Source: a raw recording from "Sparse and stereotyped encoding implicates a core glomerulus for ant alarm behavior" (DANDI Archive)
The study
The authors image odour-evoked calcium signals in the antennal lobe, the brain's first smell centre, of living clonal raider ants (Ooceraea biroi). They ask how alarm pheromones are represented across glomeruli and how alike this is between individuals. The collection covers alarm pheromones, general odorants and a paraffin oil control.

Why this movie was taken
It is one trial of the unilateral alarm pheromone series, in a worker 92-99 days into adulthood (ObirOrco-QF2, 15xQUAS-GCaMP6s, ie1-DsRed). GCaMP6s in olfactory sensory neuron axons brightens as calcium rises. The alarm pheromone 4-methyl-3-heptanol (48%) was given from 2.3 to 7.3 s. Right antennal lobe; up is lateral, right anterior, though the picture may be rotated or mirrored. Left panel: fluorescence, dim planes brightened. Right panel: largest dF/F among planes against the first two volumes, black 0% or less, white +150%; falls are not shown. Each frame is a maximum projection of 8 of 33 planes (35-140 µm deep, 15 µm apart), so depth is lost. 40 frames, about 1.2 s apart, 0-47.18 s; 0.385 µm per pixel. Sideways movement was corrected; movement or depth drift can still cause speckle, patches or bright edges. Bleaching is uncorrected.

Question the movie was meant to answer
Does calcium change in the antennal lobe around the odour pulse, and if so where, when and for how long?

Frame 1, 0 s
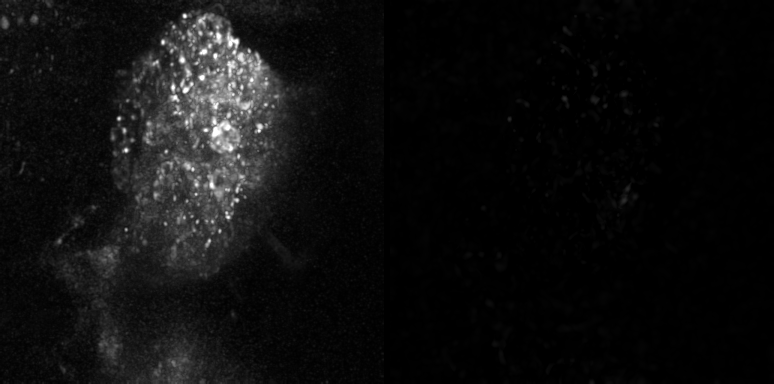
The antennal lobe of this living ant is at rest, about two seconds before the alarm pheromone arrives. The lobe is the oval neuropil that fills with olfactory sensory neuron axons. Their cell bodies sit in the antenna, and each neuron's receptor, working with the co-receptor Orco, opens a cation channel when its odorant binds. Spikes then travel to the lobe, and calcium enters the axon terminals and drives transmitter release onto projection neurons and local interneurons. In insects generally, axons sharing a receptor converge on the same glomerulus, and clonal raider ants have about 500 of these, so an odour can be read as a set of active glomeruli. Here GCaMP6s reports the sensory input, not the lobe's output.

Resting fluorescence already outlines some rounded glomeruli, with one in mid-lobe much brighter than its neighbours. That glomerulus may hold more indicator, denser axons or higher resting calcium; brightness alone cannot say. The many bright puncta are probably axonal swellings or indicator-rich deposits. The dF/F map is almost empty, as expected because this volume is part of its own baseline; the faint specks there follow no glomerular shape. The pulse of 4-methyl-3-heptanol will test whether calcium rises across the lobe or in only a few glomeruli.

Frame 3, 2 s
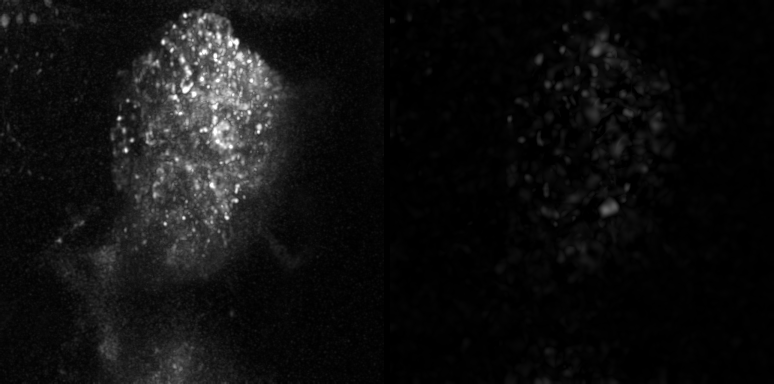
The pheromone valve has only just switched, and no rise in axon terminal calcium can yet be tied to the odour. At 1 s the dF/F map was nearly empty. Now weak speckle covers the whole lobe, and a compact, roughly glomerulus-sized patch stands out medial to the bright resting glomerulus, well below the top of the scale. Sensory neurons tuned to 4-methyl-3-heptanol would need odour to reach the antenna, fire, and load their terminals with calcium, while GCaMP6s itself rises over hundreds of milliseconds. A patch already at its height within this volume is very early for that chain.

The fine structure of the lobe changes more between 1 and 2 s than in the volume before, and the bright glomerulus looks different, so the tissue has probably shifted away from the depth at which its baseline was taken. That would produce lobe-wide speckle and could produce the patch. In another trial of this ant with a different pheromone, 4-methyl-3-heptanone, a weaker patch also appears at this place soon after the valve command, which again favours a shift at the start of recording over recognition of this odour. True sensory input should build while odour is present; displacement should come and go with the tissue.

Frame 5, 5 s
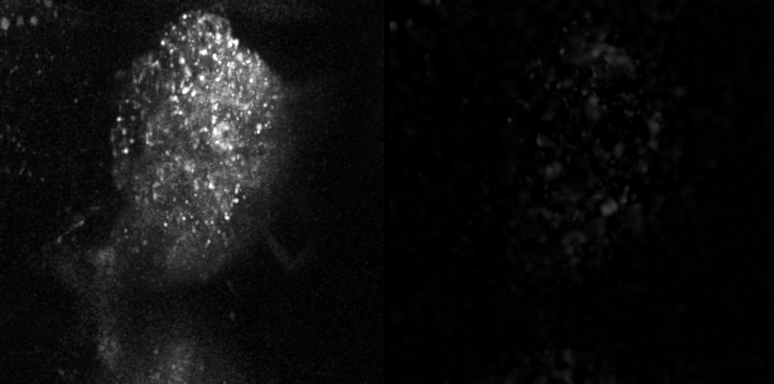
Halfway through the pulse, the lobe shows no convincing calcium response to 4-methyl-3-heptanol. The compact patch medial to the bright resting glomerulus stays in place through three volumes, so it is not random flicker, but it loses over a third of its strength by 4 s and then holds instead of building. Axons that keep firing would add calcium to their terminals over seconds, so a patch that is highest at the start and then weaker fits neuropil displaced from its baseline depth better than sensory input. A brief onset burst that adapted cannot be excluded.

Much of the scattered speckle has faded, as expected if it came from movement. A diffuse area near the lateral end of the lobe persists, and a faint rounded patch has appeared posterior to the compact one. Both are about glomerulus-sized or larger but very weak. The odour may not have reached the receptors in full: it must travel from the valve to the antenna before any axon can respond.

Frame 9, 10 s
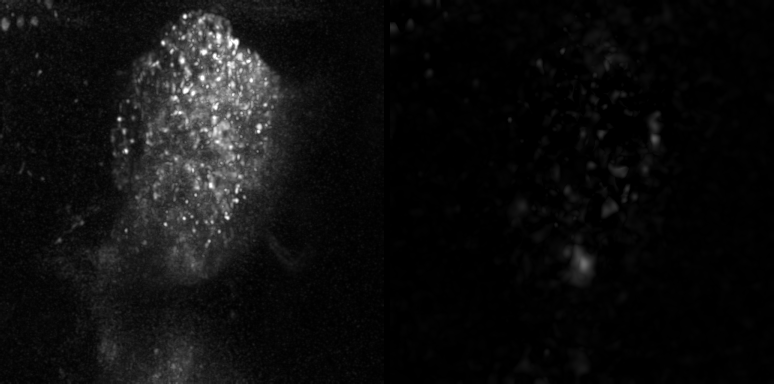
Calcium is now probably rising in olfactory sensory neuron axons at a few separate sites, as the pheromone pulse ends. A patch at the medial end of the lobe is faint at 8 s and climbs by 10 s to near mid-scale, and fluorescence at its centre rises by about 45% in the same place. A small spot at the anterior edge of the lobe also strengthens from 8 s, and a patch between the bright resting glomerulus and the earlier compact patch appears by 10 s. Few glomeruli responding is what is known for alarm pheromones in this ant (PMC11265976).

The start, about six seconds after the valve command, fits slow odour arrival at the antenna followed by calcium build-up. In related recordings from this laboratory, responses are usually not detected in the first five volumes and peak activity is taken from volumes 9-14 (PMC11265976); this is volume 9. In another trial of this ant with the same pheromone, the medial-end patch and the anterior-edge spot rise at the same places and almost the same times, whereas neither does with 4-methyl-3-heptanone. A chance drift in depth would not be expected to repeat this way, and the lobe's fine structure changes no more than usual between 8 and 10 s. A response to odour offset remains possible. The bright glomerulus also looks less ring-like, but it has been dimming steadily since about 2 s, so that is not an event of this moment. The earlier compact patch does not join the rise.

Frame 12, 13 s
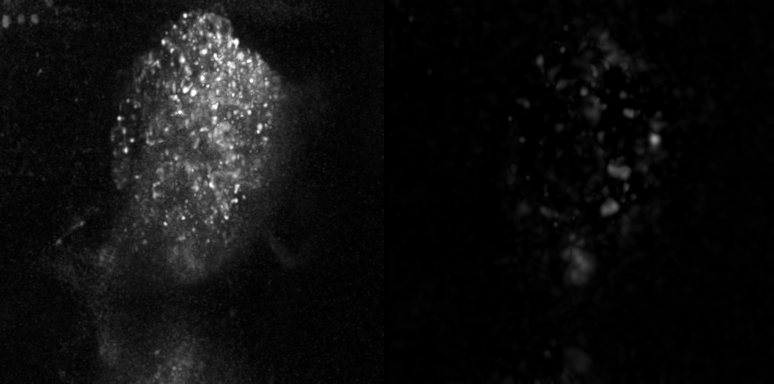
Calcium stays raised in several places after the pulse, and the sites now differ in time course. The medial-end patch holds until 12 s and then dims slightly at its centre, by about a quarter from its 10 s level, while staying in place. The anterior-edge spot keeps building and becomes the strongest signal in the map, at roughly half of full scale. Separate groups of axons are therefore probably carrying the pheromone signal with different speeds, as could happen if their receptors differ in affinity or odour lingers around the antenna.

Two compact patches medial to the bright resting glomerulus need separate readings. The one nearer to that glomerulus, which appeared at 10 s, grows steadily and may be a third responding glomerulus. The more medial one, present since 2 s, jumps between 11 and 12 s just as the fine structure around it changes, and a diffuse mid-lobe area strengthens in the same volume; for these a depth shift is likelier. A faint rise in tissue beyond the medial end of the lobe could be either, since it also appears in this ant's other trial with the same pheromone.

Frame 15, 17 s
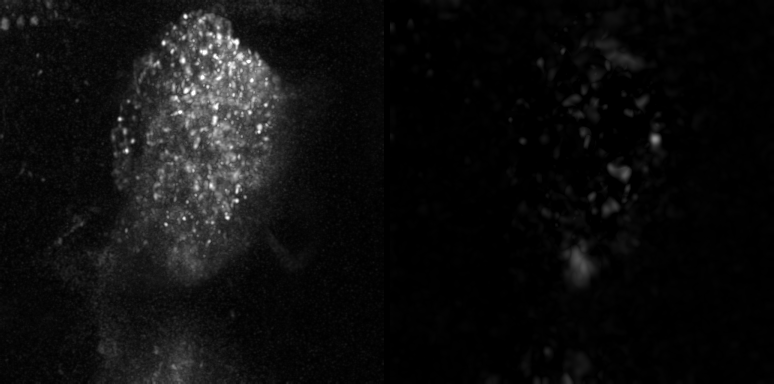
Calcium at the responding sites stays high almost ten seconds after the valve closed. The medial-end patch holds its place from 13 to 17 s and if anything brightens slightly, and the anterior-edge spot barely changes. GCaMP6s alone releases calcium within a few seconds, so these terminals are probably still receiving spikes or still clearing calcium, perhaps because pheromone lingers on the antenna or stays bound to its receptors. In flies, too, some sensory axon responses are prolonged beyond the odour (PMC5960692), and in another trial of this ant the signal to 4-methyl-3-heptanone also lasts many seconds past the pulse. Persistence by itself is therefore not a sign of movement here.

The rest of the lobe is less orderly. The more medial of the two compact patches dims and loses its smooth outline, while the one nearer the bright resting glomerulus changes little. Small patches come and go in mid-lobe, and specks appear beyond the lobe's medial end. Neuropil settled at a slightly different depth probably explains most of this scatter better than odour-driven input.

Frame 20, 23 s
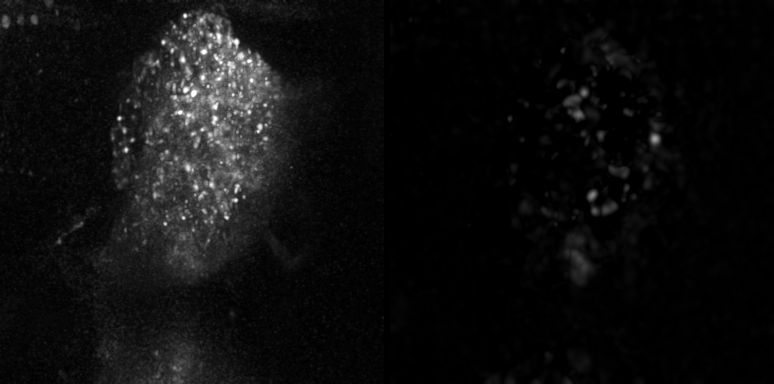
Calcium in the axons at the medial end of the lobe is probably starting a slow decline. The medial patch holds until about 18 s, then falls by roughly two fifths by 23 s and becomes patchier, nearly 16 seconds after the valve closed. This is too slow for calcium unbinding from GCaMP6s alone, so firing has probably been tailing off gradually as the odour clears from the antenna. The compact patch nearest the bright resting glomerulus also fades from 19 s, as a third response might. The anterior-edge spot hardly changes, so its axons may stay active longer.

Other places change in ways that do not fit the odour. A pair of small patches lateral and slightly posterior to mid-lobe strengthens sharply between 17 and 18 s, then eases slightly, and a small spot just medial and posterior to the fading compact patch grows. Abrupt rises this long after the odour are probably displacement, although spontaneous firing cannot be excluded. No lobe-wide response has emerged: input to the lobe is sparse.

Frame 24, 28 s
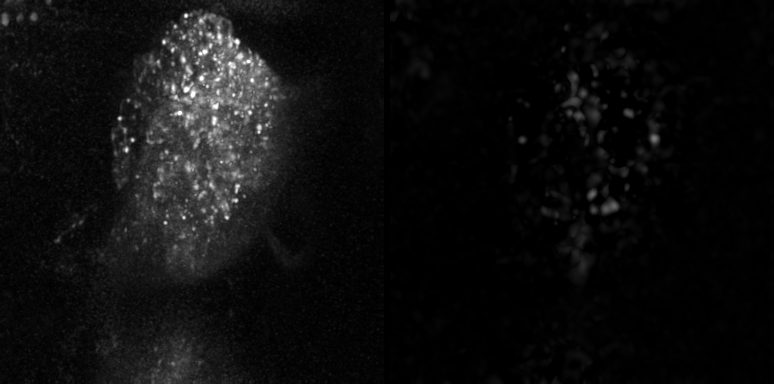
Calcium in the axons at the medial end of the lobe keeps falling, as expected for a sensory response that is ending. The medial patch dims from 23 to 28 s to well under half its height at 18 s, and the compact patch nearest the bright resting glomerulus fades further. The gradual course, with the patch staying in place, fits terminals clearing calcium as firing dies away; bleaching and slight drift may add to it. The anterior-edge spot is still the strongest signal, peaking at about 25 s before it begins to fall.

Movement is also clearly present. The more medial compact patch brightens again until 27 s, a small spot beside the cluster lateral and posterior to mid-lobe grows strongly, and the neuropil next to it brightens diffusely. Between 27 and 28 s that spot drops by more than half in one volume, the anterior-edge spot dims, a new elongated patch appears next to the lateral cluster, and faint signal arises outside the lobe. Opposite changes in one volume, reaching beyond the neuropil, point to the tissue moving. The late peak and drop at the anterior edge may therefore be partly displacement.

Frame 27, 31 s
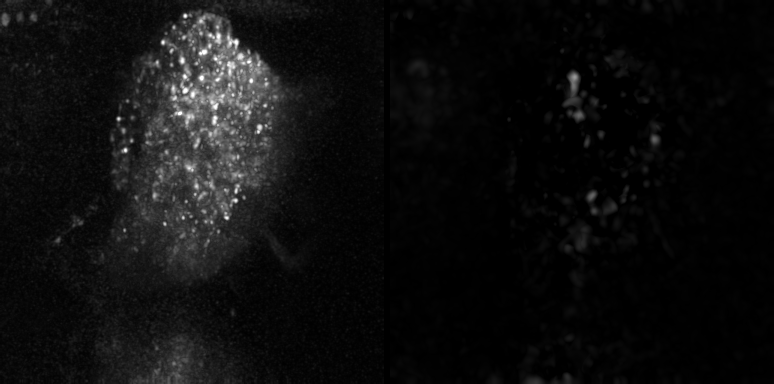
Calcium at the medial end of the lobe has almost returned to its resting level by 31 s, about 24 seconds after the pulse. The centre of the medial patch is barely above baseline, and the compact patch nearest the bright resting glomerulus has nearly gone too. The anterior-edge spot is dimming more slowly and is still clear. The responding axons have therefore probably fallen silent at different times rather than together.

One small site lateral and posterior to mid-lobe does the opposite. The elongated patch that appeared there by 28 s grows steadily until 31 s and becomes the strongest signal in the map. Axons firing spontaneously could load GCaMP6s gradually like this. However, the patch emerged with a tissue shift, is narrow, and grows while the diffuse area beside it fades, so neuropil slipping into the imaged depth is likelier. The more medial compact patch dims in one step between 28 and 29 s, and faint signal persists beyond the posterior side of the lobe, again as movement would produce.

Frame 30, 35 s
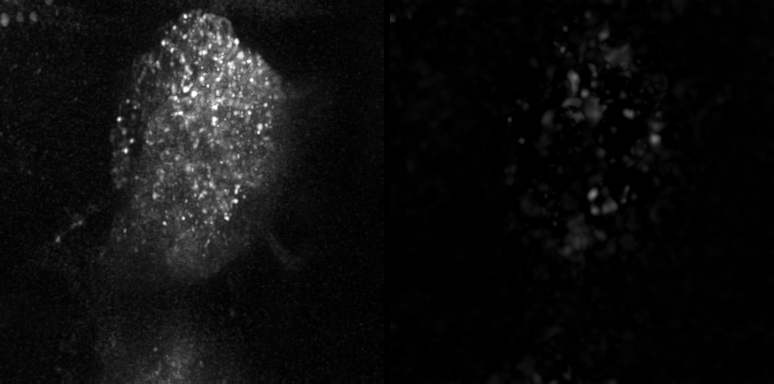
Weak signal is spreading through many parts of the lobe, but this is probably not a delayed pheromone response. From 33 to 35 s a diffuse, roughly glomerulus-sized area returns just anterior and medial to the elongated patch, probably the same one that faded before 31 s. A small spot between mid-lobe and the anterior edge also strengthens, as do a diffuse area near the lateral end and a faint patch just lateral to the former medial-end response. Axons there could be firing spontaneously, and slow regrowth would suit GCaMP6s. Yet about 28 seconds after offset, with many faint patches rising together while the lobe's fine structure departs further from its baseline state, neuropil drifting in depth is likelier.

The medial-end site itself stays at baseline, so its response has ended. The anterior-edge spot persists with little change, either as a long-lasting response or because that neuropil is still displaced. The elongated patch has stopped growing and dims slightly, so its growth to 31 s was not the start of a sustained calcium rise. Signal outside the lobe weakens.

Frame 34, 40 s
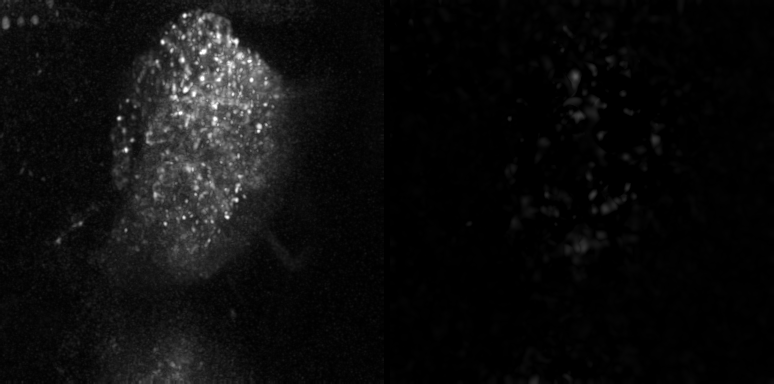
The axon terminals show less apparent calcium almost everywhere, and no new response to the pheromone appears. The compact medial patches and the anterior-edge spot stay strong until 36-38 s, then fade markedly by 40 s, while the diffuse lateral area is nearly gone. The area beside the elongated patch dims at 36 s, partly recovers at 38 s, then fades again.

These sites rose at different times and now fall together, more than 30 seconds after odour offset, while the lobe's fine structure comes to resemble its baseline state more closely again. Neuropil moving back toward its baseline depth is therefore the likelier cause of the shared step. Bleaching should add a slower decline and would not by itself explain the partial recovery. At the anterior edge the step comes on top of a decline under way since about 25 s, so the end of a long sensory response may contribute there. The elongated patch outlasts most others and is now among the strongest, so the return is uneven; weak local firing there remains possible.

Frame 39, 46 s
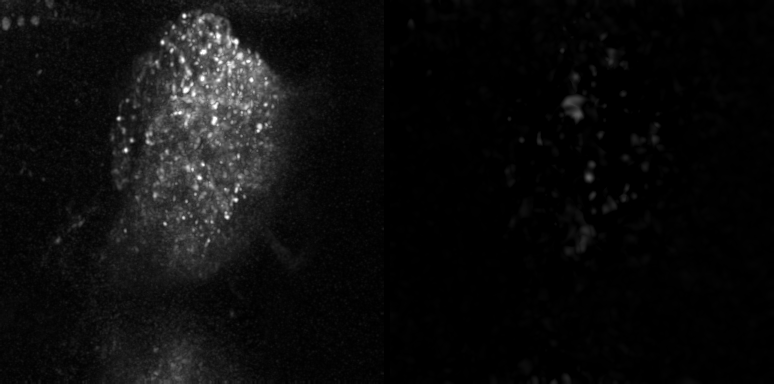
Calcium in one small site lateral and posterior to mid-lobe may be rising again, but almost 40 seconds after the pheromone ended this is hard to link to the odour. The paired patches there brighten gradually from 41 to 46 s and become one of the two strongest signals, while the elongated patch just lateral to them and the diffuse area on their anterior side fade. Spontaneous firing could load GCaMP6s slowly in these axons, but opposite changes in adjoining neuropil fit depth drift better. A compact spot in the medial half also strengthens within one volume, by 41 s, then holds. The return toward baseline depth I inferred at 40 s was therefore incomplete.

The two sites that rose around the end of the pulse are now quiet or nearly so: the medial-end site is at baseline, with only a weak patch in the neuropil just lateral to it, and the anterior-edge spot is faint. Pheromone-driven input has probably ended in both. Responses in planes left out of this projection, or too weak to stand out from movement, cannot be excluded.

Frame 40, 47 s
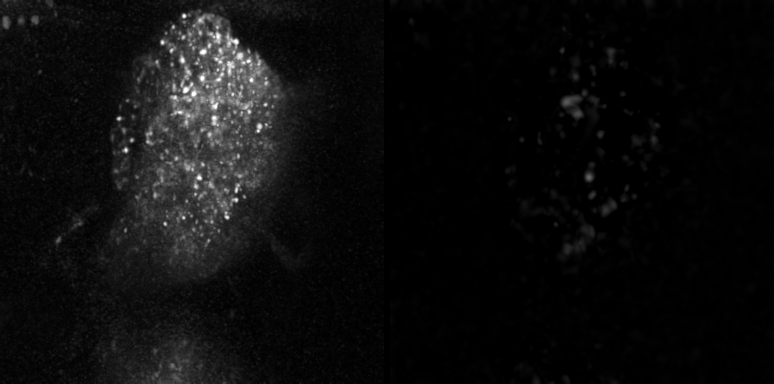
The axon terminals show no new calcium event in this last volume, almost 40 seconds after the pheromone ended. The paired patches lateral and posterior to mid-lobe keep their place and shape but stop brightening, so the rise I followed from 41 s gains no further support as building activity. The compact spot in the medial half also holds.

Elsewhere the changes are small: a patch between that spot and the medial end looks slightly fuller, the weak patch just lateral to the former medial-end response shifts its outline, and faint signal appears near the posterior edge. Each is about as large as the flicker between neighbouring volumes, so slight depth movement is enough to explain them.

The lobe therefore ends the trial with its medial-end response over, the anterior-edge spot nearly so, and scattered weak signals elsewhere. The scattered remnants are mostly at sites that did not follow the odour, so they probably reflect displaced neuropil, with weak spontaneous firing still possible.

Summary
Olfactory sensory neuron axons bring odour information from the antenna into the lobe's glomeruli. When they fire, calcium enters their terminals, drives transmitter release and brightens GCaMP6s. At 0 s the lobe was at rest, with one bright, ring-like glomerulus and many puncta. From 2 s weak speckle and a compact patch appeared, probably because the tissue shifted from its baseline depth. Around the end of the pulse (2.3-7.3 s), two sites brightened. A patch at the medial end rose from 8 s to near mid-scale by 10 s, held until about 18 s and returned to baseline by about 31 s. A small spot at the anterior edge rose from 8 s, stayed strong until about 25 s and then faded unevenly. In another trial of this ant with the same pheromone both sites rose at the same places and almost the same times, so calcium driven by the odour is the likeliest cause. Other patches rose and fell on their own schedules, some in abrupt steps and sometimes together with signal outside the lobe; neuropil shifting in depth probably explains most of them, with weak spontaneous firing possible.

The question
Probably yes, but in very few places and late. The medial-end and anterior-edge sites rise from about 8 s, some six seconds after the valve command, and last about 20 seconds or more. The delay is probably odour travel to the antenna plus calcium build-up; related recordings from this laboratory take peak activity from volumes 9-14 (PMC11265976), which here is 10-16 s. Lingering odour or prolonged firing could explain the long duration. A patch medial to the bright glomerulus, rising from 10 s and gone by about 33 s, may be a third response: this ant's axons at about that place respond strongly to 4-methyl-3-heptanone, but they did not in the repeat with this pheromone. The sparse pattern agrees with what is known for alarm pheromones in this species (PMC11265976). The early compact patch and the later patches (23, 35 and 47 s) have no clear link to the odour. Two limits remain: the replication comes from one other trial, which also had a site not active here, and no paraffin oil trial was compared. Weak responses, or responses in planes left out, cannot be excluded.

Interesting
1. The bright glomerulus fades steadily from about 2 s and ends near 60% of its starting brightness, more than equally bright neuropil elsewhere (about 84%). It does the same in two other trials of this ant, including one with a different pheromone, so odour-specific inhibition is unlikely. Bleaching, a fall in high resting calcium or drift in depth could each contribute. Recording without odour, with a calcium-insensitive label, would separate these. Confidence in the fading is high, in its cause low.

2. The medial-end and anterior-edge sites respond in both trials of this ant with the alcohol 4-methyl-3-heptanol, but not in the one with the ketone 4-methyl-3-heptanone. Their axons might carry receptors that prefer the alcohol; a glomerulus with that preference is known in this ant (PMC11265976), but I cannot tell whether either site is it. Repeated pulses of both odours and of paraffin oil, with all planes matched to an atlas and odour measured at the antenna, would test this and separate onset from offset responses. Confidence is moderate that they respond, low that they are selective.

3. Bright puncta are dense in the lateral lobe and sparse toward the medial end, and many persist throughout. They could be calcium-rich axonal swellings or indicator deposits in lysosomes, which I cannot tell apart here. Staining for presynaptic and lysosomal markers, plus strong stimulation to see whether puncta brighten, would test this. I am fairly sure of the uneven distribution, but projection could exaggerate it.

